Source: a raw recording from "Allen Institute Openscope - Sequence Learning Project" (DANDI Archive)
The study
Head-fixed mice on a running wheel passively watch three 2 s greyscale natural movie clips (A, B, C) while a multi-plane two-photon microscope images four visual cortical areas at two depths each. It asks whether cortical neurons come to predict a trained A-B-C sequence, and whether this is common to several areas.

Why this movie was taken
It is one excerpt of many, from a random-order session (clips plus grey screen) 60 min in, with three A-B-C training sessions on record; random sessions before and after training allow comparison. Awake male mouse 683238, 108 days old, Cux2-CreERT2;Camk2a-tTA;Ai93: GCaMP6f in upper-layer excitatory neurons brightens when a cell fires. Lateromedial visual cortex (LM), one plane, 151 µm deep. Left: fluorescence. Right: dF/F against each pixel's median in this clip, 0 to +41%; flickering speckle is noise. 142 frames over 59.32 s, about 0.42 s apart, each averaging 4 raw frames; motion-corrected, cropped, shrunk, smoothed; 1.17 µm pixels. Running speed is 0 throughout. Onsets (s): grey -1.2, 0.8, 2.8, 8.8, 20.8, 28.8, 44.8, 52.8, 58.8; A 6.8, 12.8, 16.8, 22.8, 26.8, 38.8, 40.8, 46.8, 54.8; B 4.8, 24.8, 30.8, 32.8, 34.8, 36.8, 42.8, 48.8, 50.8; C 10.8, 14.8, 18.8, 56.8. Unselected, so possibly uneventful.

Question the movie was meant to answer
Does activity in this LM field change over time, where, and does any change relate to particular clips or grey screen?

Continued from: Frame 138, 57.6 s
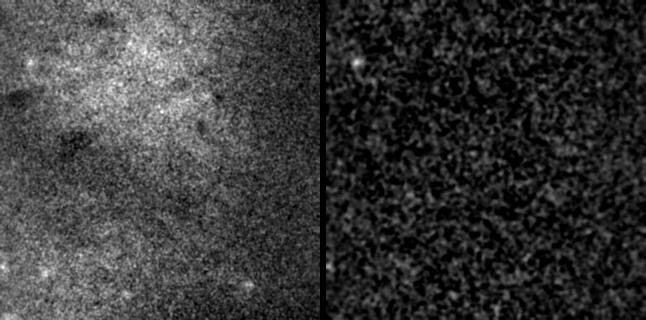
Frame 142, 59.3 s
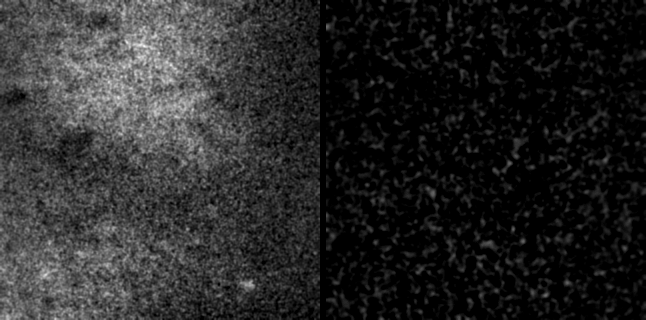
The local neurons return to near silence as clip C gives way to grey, ending the recording without a population response at clip offset. The cell beside the edge vessel loses its signal by 58.1 s, 1.3 s into C, as GCaMP6f clearance after a brief burst would predict. A faint focus at the field edge at 58.1 s lasts one frame. At 58.9 s, 0.1 s into grey, a weak ring-like patch in the bright neuropil could be a few spikes in one soma, but it is gone by 59.3 s. The opposite-corner cell stays at its dim resting level.

Over the minute, sparse firing passed between neurons under every condition. Yet some firing was tied to the clips: a small group of neurons fired repeatedly about 1.0 to 1.6 s into A, each in some presentations only, and the vessel-side cell responded, often weakly, about 1 s into B. The brightest neuropil neuron took part in five of nine A clips but also fired once in C, so its tuning is a preference rather than strict selectivity. Network state or spontaneous activity probably explains the misses and the bursts under grey.

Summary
These layer 2/3 pyramidal neurons in LM receive visual input and exchange signals with one another and with other areas. Spiking lets in calcium, which brightens GCaMP6f; clearance then dims it. The local population fired sparsely, with activity passing between individual cells. It was near baseline at 0.0 s under grey. Single cells fired in B at 5.9 s and in A at 8.0 s, then staggered bursts crossed the C-to-A switch from 12.6 s. One neuropil neuron fired intensely in A from 14.3 s, and the same neuron surged in A again at 18.1, 24.4, 27.8 and 48.4 s. An ensemble including the gap-side neuron, with a real rise in the bright neuropil, was active during B from 25.2 to 26.5 s, then collapsed. The opposite-corner cell burst under grey at 46.3 to 46.7 s. Later B clips passed almost silently, and the field was quiet again at 59.3 s. Most other diffuse changes repeat with each clip and appear in vessels too, so they probably reflect screen light reaching the detector.

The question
Yes: activity changes over time in separate, soma-sized places, and part of it is related to the clips. A drew the clearest responses. The brightest neuropil neuron fired in five of nine A clips; the far-flank neuron at 8.0, 40.0 and 42.1 s; a second neuropil neuron at 13.9, 18.1 and 42.1 s; and a focus at the far field edge at 8.0, 13.9, 24.0, 42.1 and, weakly, 56.0 s. Most of these came 1.0 to 1.6 s into A, and chance shuffling of clip labels rarely gave such a preference (p about 0.003 or less). The vessel-side cell preferred B, at 5.9 and 43.8 s and faintly at 34.1, 37.9 and 52.2 s. Responses were unreliable, the brightest neuron also fired in C (20.2 s), C had only four presentations, and bursts also arose under grey (30.7, 46.3 s). These delays were picked out in the same minute that was tested, so repeats are needed. One minute cannot show sequence prediction or learning.

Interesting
1. A late moment in A seems to recruit a small group of neurons, but a varying subset each time. In V1, natural images are likewise carried by sparse neurons that vary from trial to trial [PMC7018721]. I am fairly confident of the preference, less of its cause; test it with many A repeats, shuffled frames, and pupil tracking to measure arousal.

2. The opposite-corner cell burst under grey and stayed bright for over 1.7 s, with a faint dendrite-like line at 46.3 s. This outlasts GCaMP6f decay, so prolonged spontaneous spiking is likely. I am fairly sure of the burst, not of its cause; faster imaging with targeted electrical recording would separate spiking from slow clearance.

3. The field-edge neuron flashed near clip switches at 13.0, 18.9, 32.8, 34.9, 37.0 and 45.0 s, but not at most other switches, and also fired mid-clip at 26.1 s. It might respond to the visual jump between clips. Low confidence, because the cell is cropped by the field edge; test it with a wider field, z-motion tracking and many pairs of clips with known jumps in the image.

